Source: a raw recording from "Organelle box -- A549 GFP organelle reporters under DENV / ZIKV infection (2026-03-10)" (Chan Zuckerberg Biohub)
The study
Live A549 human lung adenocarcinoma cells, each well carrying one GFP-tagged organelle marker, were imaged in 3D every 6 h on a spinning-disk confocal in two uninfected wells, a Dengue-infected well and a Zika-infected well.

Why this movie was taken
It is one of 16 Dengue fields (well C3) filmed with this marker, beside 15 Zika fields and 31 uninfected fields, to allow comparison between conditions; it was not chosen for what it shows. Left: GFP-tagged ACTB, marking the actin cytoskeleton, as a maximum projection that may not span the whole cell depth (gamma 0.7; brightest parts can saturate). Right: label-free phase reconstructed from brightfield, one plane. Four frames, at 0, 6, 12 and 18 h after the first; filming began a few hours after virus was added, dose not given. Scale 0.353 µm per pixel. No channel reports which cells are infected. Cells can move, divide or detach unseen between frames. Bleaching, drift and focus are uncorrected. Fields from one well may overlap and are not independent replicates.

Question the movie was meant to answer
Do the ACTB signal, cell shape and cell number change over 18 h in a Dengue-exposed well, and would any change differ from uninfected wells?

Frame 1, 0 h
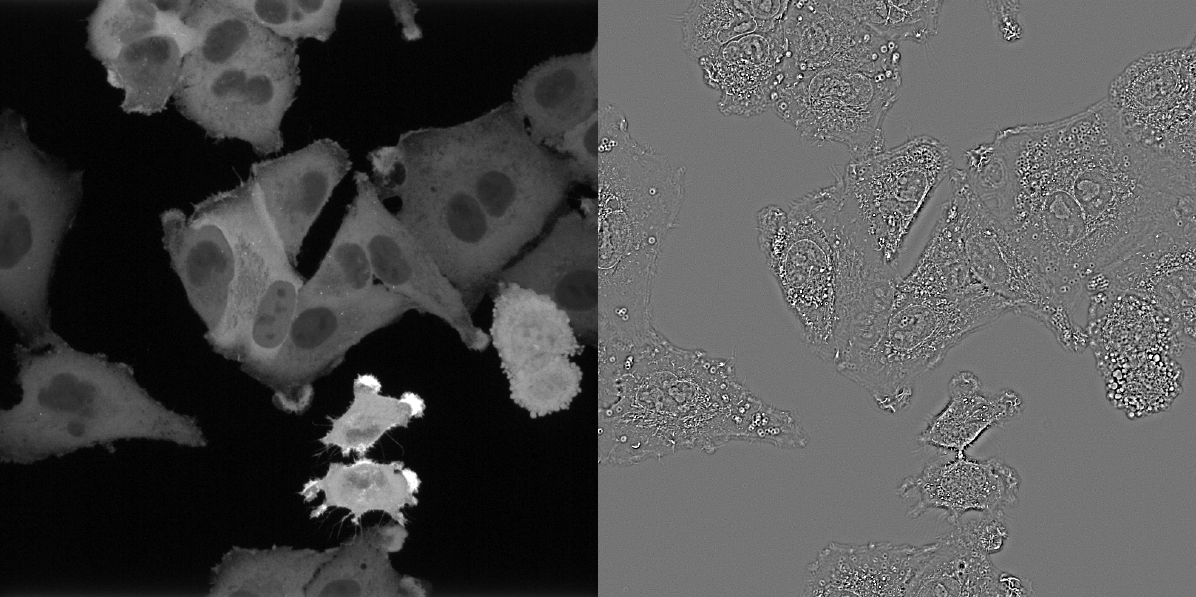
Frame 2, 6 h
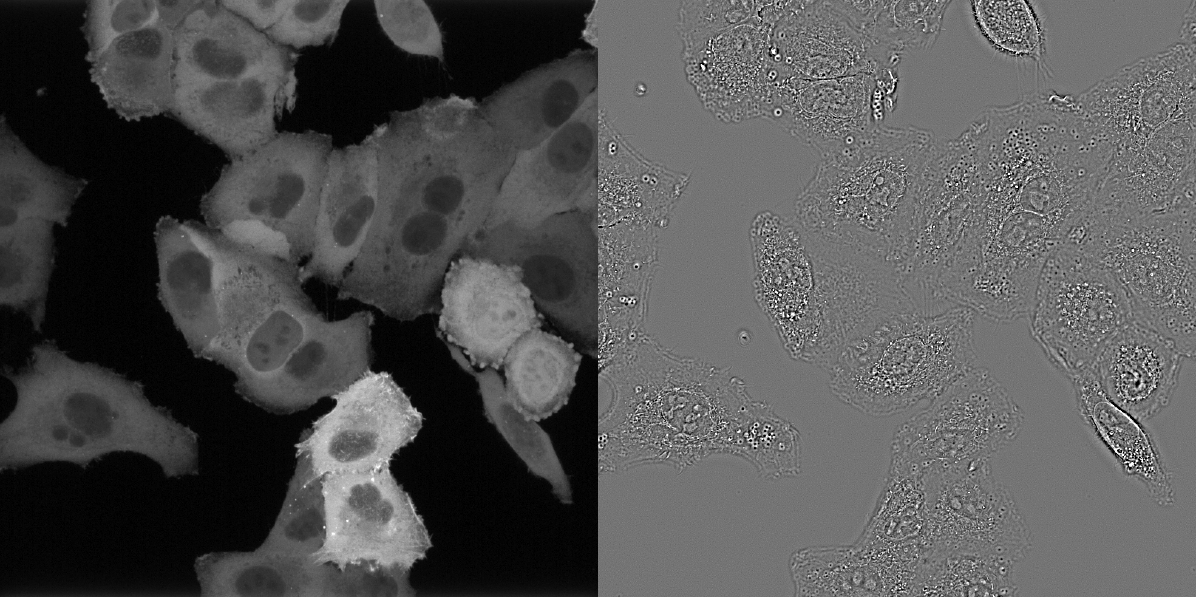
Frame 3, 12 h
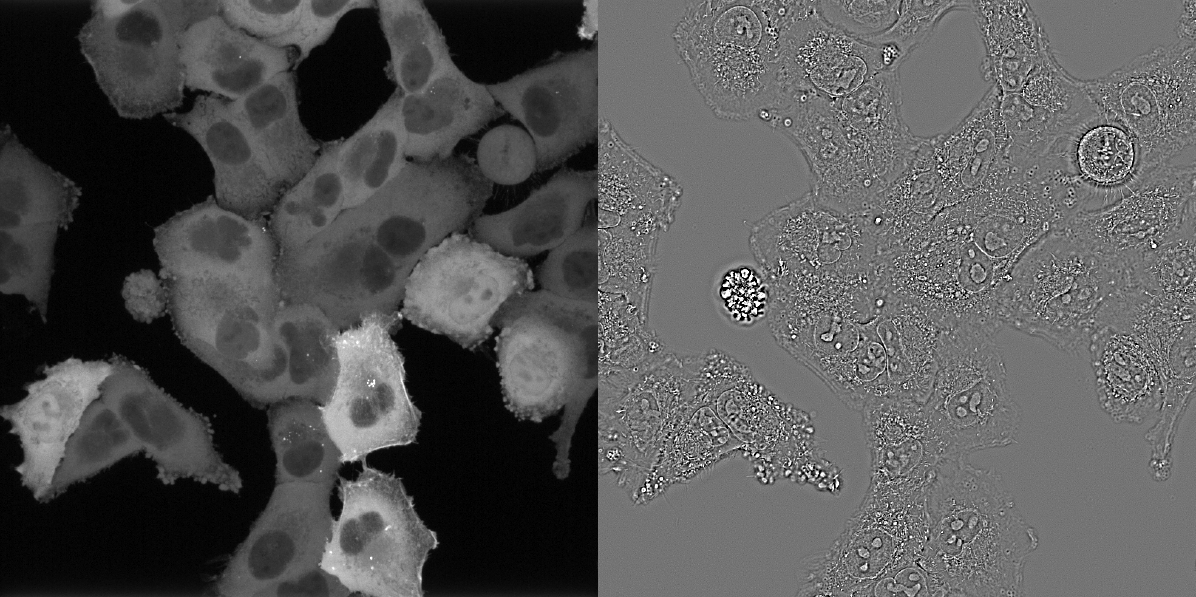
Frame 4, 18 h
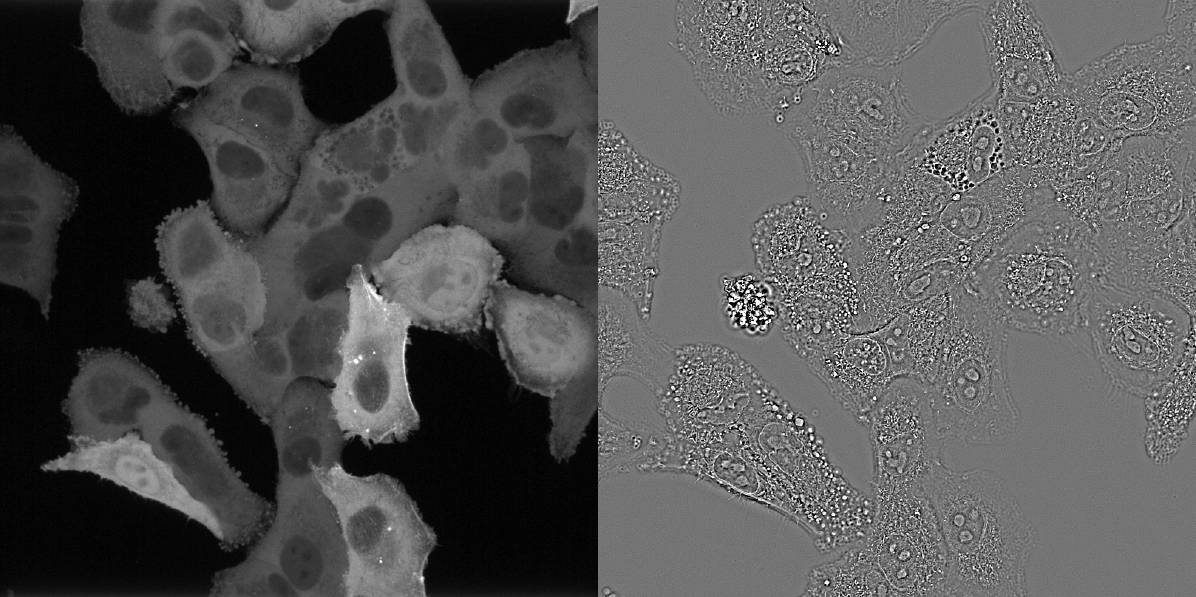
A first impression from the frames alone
ACTB-poor juxtanuclear patches appear, persist and indent nuclei. About three flat cells at 6 h and at least eight by 12 h hold a soft-edged patch beside the nucleus with roughly 0.5 to 0.7 of nearby cytoplasmic ACTB. Comparable positions were near 1 at 0 h. The patches look granular in phase, press nuclei into crescents and are still present at 18 h. A crowded organelle mass excluding cytosolic actin is the likeliest cause. Flaviviruses are known to gather remodelled ER beside the nucleus, so a diffuse ACTB signal might act as a negative-contrast reporter of such a compartment. Golgi or endosome clustering and general stress remain possible, and no marker shows infection.

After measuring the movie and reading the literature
Actin-poor patches beside nuclei in dengue-exposed cells
In one dengue-exposed field, at least six of eight measured cells at 12 h had a soft zone beside the nucleus with about half to two-thirds of the surrounding fluorescent actin; this looks like the membrane compartment these viruses are known to build, but no marker shows infection and an automatic count did not separate dengue-exposed from uninfected wells at 18 h.

What is missing comes first: no viral, ER or DNA label exists, the z-stacks are not available, there is one Dengue well, and an automatic count made to test the finding did not separate conditions at 18 h (Dengue 10/23 nuclei, uninfected 18/52, Zika 6/14).

What is seen: in this field, flat A549 cells hold soft-edged zones beside the nucleus, darker than cytoplasm but brighter than the nucleus. At 12 h six of eight measured cells had 0.52-0.71 of cytoplasmic actin and two had 0.82 and 0.91; at 18 h three valid readings were 0.47-0.73. One cell already had a patch at 0 h, at 0.66-0.78, so not all appeared during filming. The zones look granular in phase, but measured texture is only slightly above nuclei and often no higher than cytoplasm. Several nuclei are crescents, yet nuclear solidity does not differ between conditions.

Is it linked to virus? In shuffled crops scored by eye at 18 h, clear patches were found in 8/20 nuclei of two Dengue fields, 3/9 of a Zika field and 2/25 of three uninfected fields; none of 33 at 0 h. I had seen most movies beforehand, cells are not independent, and the Zika difference is not significant (p = 0.10). In the main movie the automatic count rises from 3/12 to 9/15 by 12 h, but it also flags uninfected nuclei that look clear by eye, so it is not specific. Uninfected discs ran from 0.66 to 1.08 and two Zika discs read 1.05. The link to dengue exposure is suggestive in two fields of one well, no more.

The likeliest explanation, about 60%, is compact membrane, probably virus-remodelled ER, displacing soluble actin. That is inferred from position, timing and literature. Ordinary organelle clustering is the main rival. A maximum projection that misses part of the cell could exaggerate a patch, although a maximum tends to hide exclusion.

The kind of structure is known. Zika gathers ER beside a bean-shaped nucleus and DENV-2 does likewise; live ER imaging shows perinuclear compartments; A549 cells show one-sided clustering with Zika and West Nile; unstained phase imaging shows such structures with Japanese encephalitis virus. The record has no paper. Only the GFP-actin negative contrast was not found in print; dsRNA, NS3 and ER staining with blind scoring of all fields would test it.

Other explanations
1. Ordinary Golgi/lysosome/pericentrosomal crowding or stress (about 25%). For: an uninfected patch at 0.66, two positive uninfected nuclei, automatic counts alike at 18 h. Against: most uninfected perinuclear discs 0.90-1.08.

2. Well, density or clone difference (about 10%). One Dengue and one Zika well; not excluded.

3. Projection (about 5% as sole cause). A maximum projection that misses part of the cell depth could show a local thin or organelle-filled slab as a patch. A maximum tends to hide exclusion rather than create it, but only z-stacks can decide.

4. Second nuclei or lobes: explain the small round dark spots, not patches brighter than the nucleus of the same cell (all 11 valid main-movie discs). No DNA stain.

5. Cell overlap: spoiled some reference discs and probably inflates the automatic count; does not explain soft ovals within one cell.

6. Saturation or scaling: at most 0.11% saturated pixels; ratios linearised.

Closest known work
Nearest: PMC8699624 (opened, matching passages). ZIKV gathers ER into one compartment beside the nucleus in 23% of infected cells at 12 h and 79% at 24 h, with a concave "bean-like" nucleus; DENV-2 forms similar ones and appears slower. Same: position, shape, timing. Differs: ER and viral markers, infection shown, no actin exclusion in the passages read.

PMC10754076 (opened, passages): live imaging of ER concentrated in perinuclear compartments of 50-300 µm2 from about 16 hpi; DENV also; HeLa.

PMC11496782 (opened): unstained phase imaging of JEV-infected Vero cells shows perinuclear ovals identified as convoluted membranes by NS3, KDEL and dsRNA staining.

PMC13288479 (opened, passages): ZIKV and WNV vesicles cluster on one side of the nucleus in A549 cells.

PMC9640912 (opened, passages): perinuclear ER signal rises in live DENV-infected cells.

Abstracts only: PMC7708840, PMC12968617, PMC10766649. Left as new: only the diffuse GFP-actin negative contrast.

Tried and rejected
- Pixel-area measure: no separation; includes nuclei.
- First shuffled crop set: small, many non-nuclei; discarded before scoring.
- First hand ratios: bad references; redone with plotted positions, bad points dropped.
- Automatic per-nucleus patch area and solidity: no 18 h difference; reported as evidence against.
- The claim that uninfected granular zones "average about 1.0" was too selective; the full range is 0.66-1.08.

